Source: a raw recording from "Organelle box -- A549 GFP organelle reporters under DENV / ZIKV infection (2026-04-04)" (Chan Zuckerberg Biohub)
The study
Live A549 human lung adenocarcinoma cells, each well carrying one GFP-tagged organelle marker, are filmed in 3D on a spinning-disk confocal, either uninfected or infected with dengue or Zika virus. The collection allows organelles to be compared across these conditions over time.

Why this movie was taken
It is one of nine fields from the dengue well (C5) of the RPL36 line; Zika (C6) and uninfected (C4) wells also have nine each. It was not chosen for what it shows. Left: GFP-tagged RPL36, a ribosome marker, as a maximum projection that may not span the whole cell depth, with gamma 0.7; the brightest parts can saturate. Right: label-free phase of the same field, one plane, reconstructed from brightfield. There are five frames, at 0, 6, 12, 18 and 24 h after the first; filming began a few hours after virus was added, dose not given. Scale 0.352 µm per pixel. No channel reports which cells are infected. Cells can move, divide or detach unseen between frames. Bleaching, drift and focus are uncorrected. There is one well per condition, and fields may overlap, so they are not independent replicates.

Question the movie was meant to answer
Does the distribution or brightness of the ribosome marker, or the appearance of the cells, change over 24 h in a dengue-exposed well, and if so how?

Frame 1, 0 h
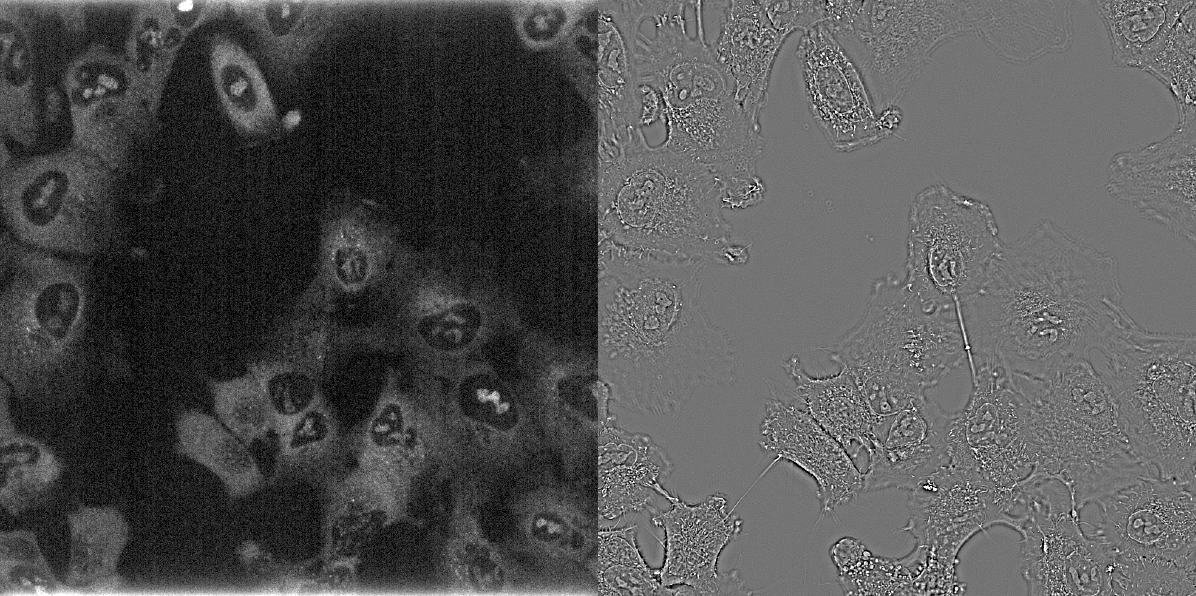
These A549 cells carry a GFP-tagged RPL36, a protein of the large ribosomal subunit, so the marker follows ribosomes from assembly to use. Ribosomal proteins are made in the cytoplasm, imported into the nucleus and joined to rRNA in nucleoli; the finished subunits are exported to translate, either free or on the ER. Here both ends of that route are labelled: nucleoli stand out as lobed bodies in a dark nucleoplasm, and the cytoplasm carries a diffuse signal, often strongest around the nucleus where ER is usually dense. The dark nucleoplasm suggests that little tagged protein lingers between import, assembly and export.

Dengue's RNA genome must be translated by these same ribosomes at the ER, and in other work infection represses host translation and viral capsid enters nucleoli. The experiment asks whether ribosome distribution or abundance shifts as infection proceeds.

At this point, hours after virus addition, most cells are flat, spread and attached, in patches separated by open substrate, with thin processes linking some of them. Nucleolar and cytoplasmic brightness already differ between neighbours, probably through expression level, biosynthetic activity or cell thickness. One elongated cell is brighter and more compact, with a small rounded body at its tip, but nothing here identifies it as infected.

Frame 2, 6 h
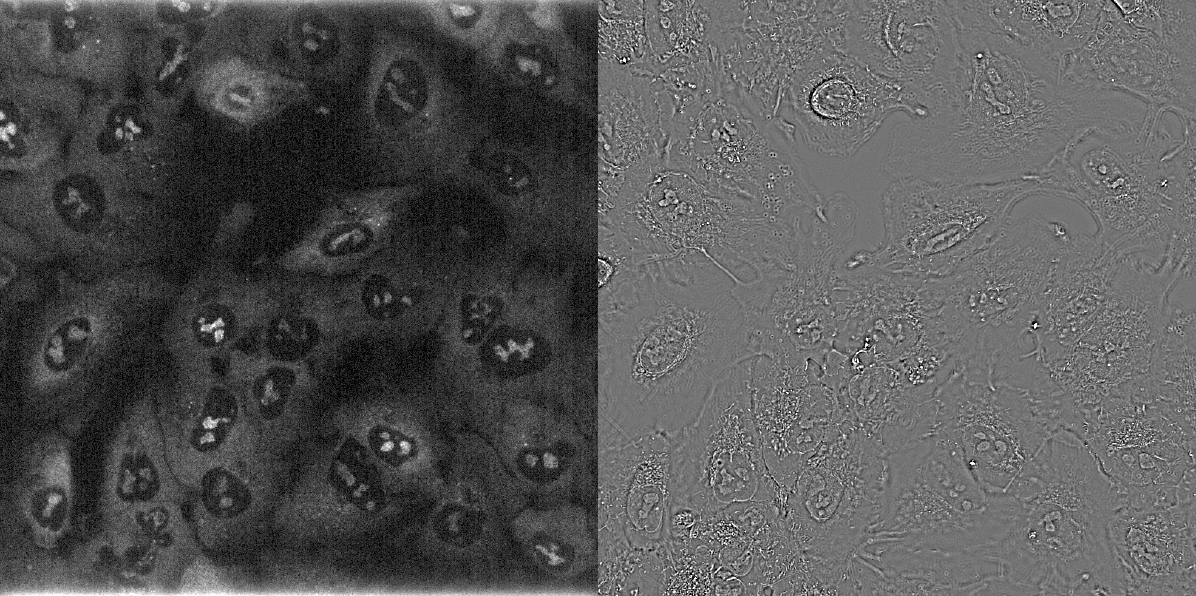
The cells have spread and moved into the open substrate, cutting the bare area from roughly 30% of the field to about 3% within 6 h. Broad, thin sheets of cytoplasm now meet along narrow borders, and more nuclei lie in the field. At the usual A549 doubling time of about a day, division alone would probably not account for so many, so migration likely contributed. Uninfected fields also close their gaps, so this is ordinary A549 behaviour, with no widespread rounding or loss.

Ribosome assembly sites remain intact: nucleoli are still compact and lobed in a dark nucleoplasm. A few are strikingly bright, but the typical nucleolus stands out from its cytoplasm about as much as before (median ratio 2.7 at 0 h, 2.9 now, with wide overlap between cells), so no general rise in subunit production is indicated. At 0 h some compact cells showed cytoplasm without a clear nucleus, so the sampled depth may have missed their nucleoli, and part of the gain in nuclei may be cells that have flattened into view. Most cells cannot be matched individually.

The bright elongated cell is probably the one that has now broadened, keeping a process with a small body at its tip, which argues against it having been dying. Nothing yet points to dengue.

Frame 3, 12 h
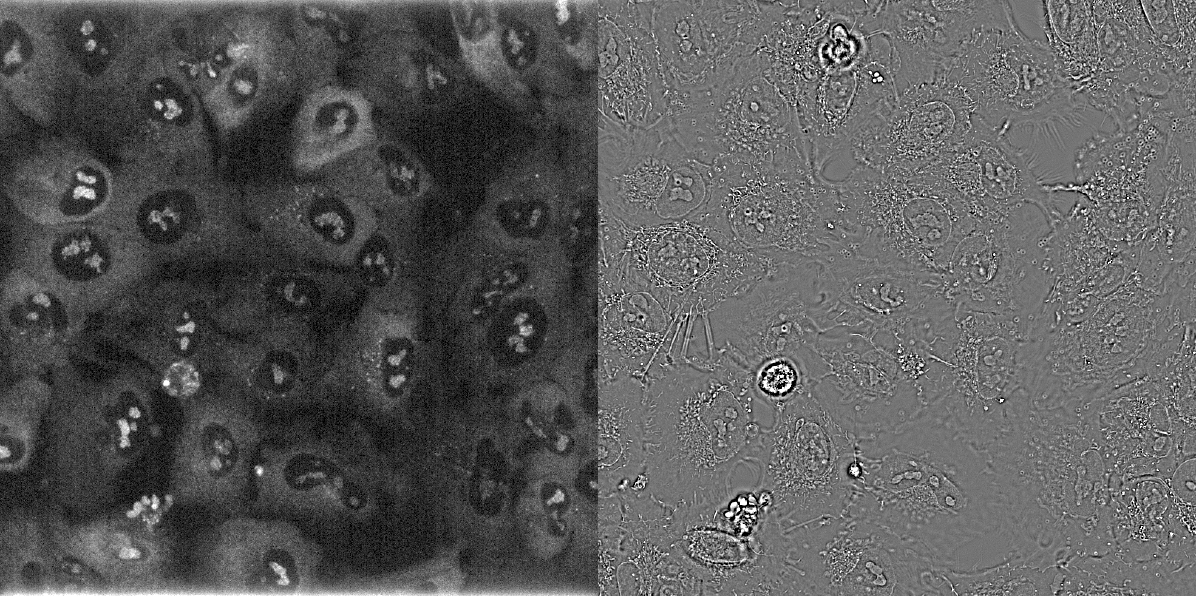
A few cells appear to have died while most keep their ribosome machinery intact. One has become a sphere about 13 µm across, with mottled RPL36 and a bright clump. Two clusters of refractile blebs, one near each end of the field and each against a living cell, also carry the marker. Their fragmentation suits apoptosis better than mitosis, where a rounded cell should be larger and smoother. These remnants could also have drifted in, since no cell is seen passing from flat to rounded.

The surviving cells continue to migrate and spread, filling much of the gap that remained at 6 h, and stout fibres at one border suggest an edge that has pulled back. Nucleoli remain lobed in dark nucleoplasm. RPL36 is modestly brighter in both pools, by about 30% in cytoplasm and 20% in nucleoli, so their balance is unchanged; uninfected fields also tend to brighten as they fill, so crowding and out-of-focus light may explain it. RPL36 puncta beside several nuclei are clearer than before, perhaps lysosomes degrading ribosomes, protein aggregates or autofluorescence.

Such refractile remnants also appear at this time in two other fields of the dengue well but in none of three uninfected fields examined. Dengue is therefore a reasonable suspect for the deaths, though with one well per condition, sparser uninfected fields and no infection reporter, this is not proof.

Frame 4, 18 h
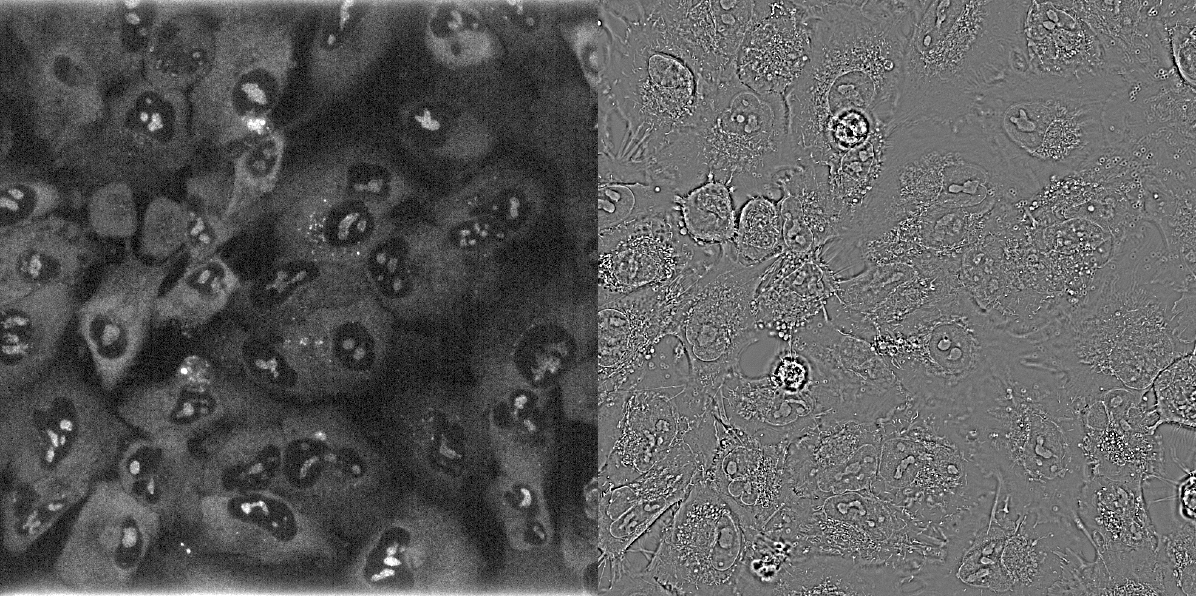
Dead remnants persist among living cells, and a few more cells lose their spread shape. Two adjacent cells about 17 to 20 µm across, compact and fringed with fine processes, may be recent daughters re-spreading. Their RPL36 is nearly uniform, with no nucleoli or dark nucleus: either nucleoli have not yet reassembled after mitosis, or the projection misses the nuclei of these taller cells. Two cells pulling back from the substrate would look similar; compact uninfected cells also show uniform RPL36, so this is not a mark of infection.

The small sphere keeps its mottled signal and bright clump beside a living neighbour, supporting a corpse over mitosis. One bleb cluster has probably become the compact bright body now against two living cells, perhaps being engulfed, though contact alone cannot show that. The other persists, but its RPL36 is reduced to a few specks. At the field's edge one cell has pulled back from bare substrate, leaving taut fibres, and a refractile sphere with marker lies beside it.

Another edge cell has a patch of small round spaces, 1 to 2 µm wide, that exclude RPL36, perhaps early vacuoles.

Puncta are brighter beside one nucleus that is probably the same cell as before, suggesting a lasting compartment or aggregate. Most nucleoli remain lobed in a dark nucleoplasm, so ribosome assembly shows no common disruption attributable to dengue.

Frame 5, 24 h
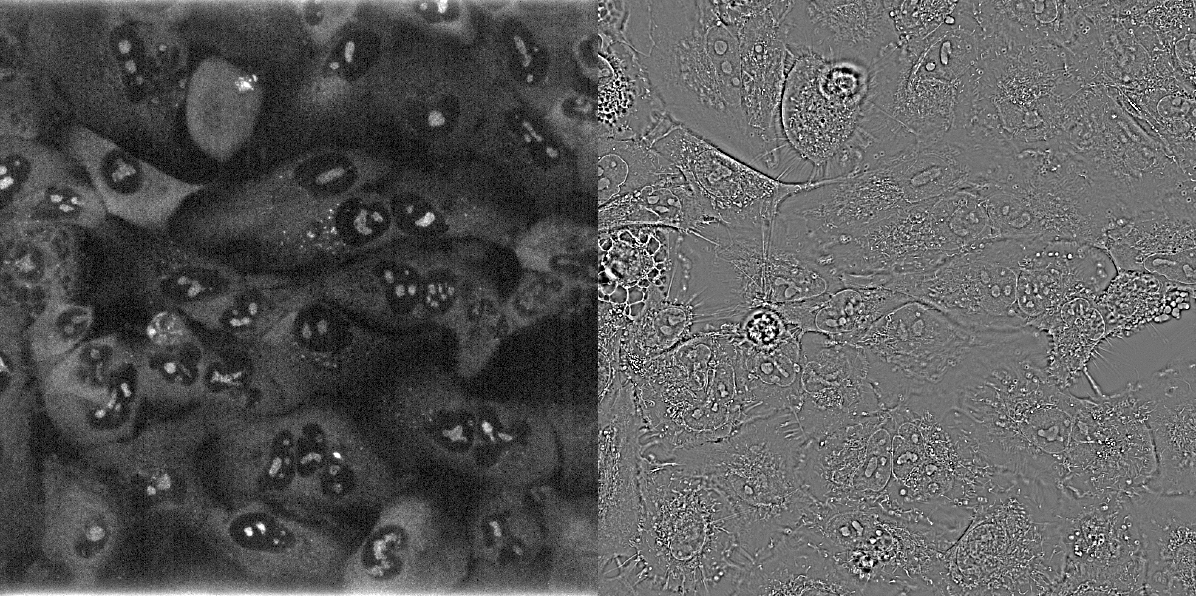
A few cells now look stressed, while ribosome assembly sites persist in the rest. One cell at the field's edge has filled with vacuoles up to about 7 µm wide; RPL36 is excluded from them and confined to the cytoplasm between, though a nucleolus remains. It occupies the place where a cell had a patch of small RPL36-free spaces at 18 h, so it is probably that cell, its vacuoles having enlarged or fused. A second cell on the same edge holds many smaller vacuoles. Zika can cause extensive ER-derived vacuolation [PMC6971992], but unrelated stress can too. Another dengue field has a cell with clusters of such vacuoles at 24 h, while three uninfected fields show no comparably vacuole-filled cell; without an infection reporter the cause stays open.

On the opposite side, two cells have narrowed, leaving retraction fibres and bare substrate. Their nucleoli are faint, and one carries blebs, possibly early death. Retraction alone also occurs in uninfected fields.

The compact pair is gone, consistent with re-spreading, though neither cell can be traced. A larger oval cell now has uniform RPL36 without nucleoli, probably because its nucleus lies outside the sampled depth, although mitosis is possible. It carries a refractile corpse with a bright clump, probably the one seen nearby at 18 h; engulfment remains unproven. The small sphere persists.

Most nucleoli remain lobed in dark nucleoplasm, so 24 h brings local changes but no common ribosomal redistribution.

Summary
RPL36 joins rRNA in nucleoli, leaves the nucleus within large ribosomal subunits and then works in the cytoplasm, so the tag marks both ribosome assembly and the mature pool. Dengue needs these ribosomes to translate its genome. At 0 h the A549 cells sat in patches with bare substrate over roughly 30% of the field. By 6 h the patches had largely merged, probably through spreading and migration with some division, although a field shift could contribute.

At 12 h a small mottled sphere and clusters of labelled blebs appeared, probably apoptotic remnants, and some persisted among living cells. At 18 h there was a compact pair, perhaps recent daughters, a cell pulling back at the field's edge, and small RPL36-free spaces in another edge cell. By 24 h that cell was probably the one full of large vacuoles, a second held smaller ones, and two others had narrowed and pulled back, one with blebs. Throughout, most cells kept lobed nucleoli in a dark nucleoplasm with diffuse cytoplasmic RPL36, so ribosome assembly sites remained organised.

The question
The movie answers this partly. Ribosome distribution shows no lasting, population-wide rearrangement. The typical nucleolus was 2.7 to 2.9 times as bright as its cytoplasm from 0 to 18 h and 3.2 times at 24 h, with wide overlap between cells. Nucleoli brightened by about 40% between 0 and 12 h and then held; cytoplasm rose to 12 h and had fallen most of the way back by 24 h. Brightness over cell-covered area also rose in three uninfected fields as they filled, so crowding, cell thickness and out-of-focus light may explain much of this.

Cell appearance does change, from open patches (0 h) to a near-continuous layer (6 h), then corpses (12 to 24 h) and vacuolated or retracting cells (18 to 24 h). Gap closure and retraction also occur in uninfected fields. Corpses differ: strongly refractile remnants were present from 12 h in all three dengue fields examined and absent at every time from three uninfected fields. This fits a virus effect, but there is one well per condition, fields may overlap, the uninfected fields began sparser and infected cells are unmarked, so it is an association. A response confined to few cells, or arising after 24 h, could be missed.

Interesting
One cell at 24 h has large vacuoles that exclude RPL36, probably enlarged from small spaces seen at 18 h, and a second has smaller ones. Another dengue field also has a vacuolated cell; three uninfected fields show none comparably filled. They could be swollen ER, endosomes or macropinosomes, from infection or other stress. The vacuolation is clear, its cause unknown. ER and endosome markers, dengue NS3 or envelope staining, and counts across more wells would separate these.

RPL36 puncta gather beside some nuclei, clearly from 12 h. They may be lysosomes degrading ribosomes, aggregates or autofluorescence. Some uninfected cells have them too, so infection is not required. LysoTracker, autophagy inhibitors and untagged cells would test their identity.

Labelled corpses stay against living cells: the small sphere from 12 to 24 h, and a bright clump that at 24 h lies over an oval cell. Neighbours may be engulfing them, which could matter for virus spread, but they may merely adhere. Contact is clear in projection and engulfment is a guess. Frequent 3D imaging with a membrane dye and a pH-sensitive corpse label would decide.

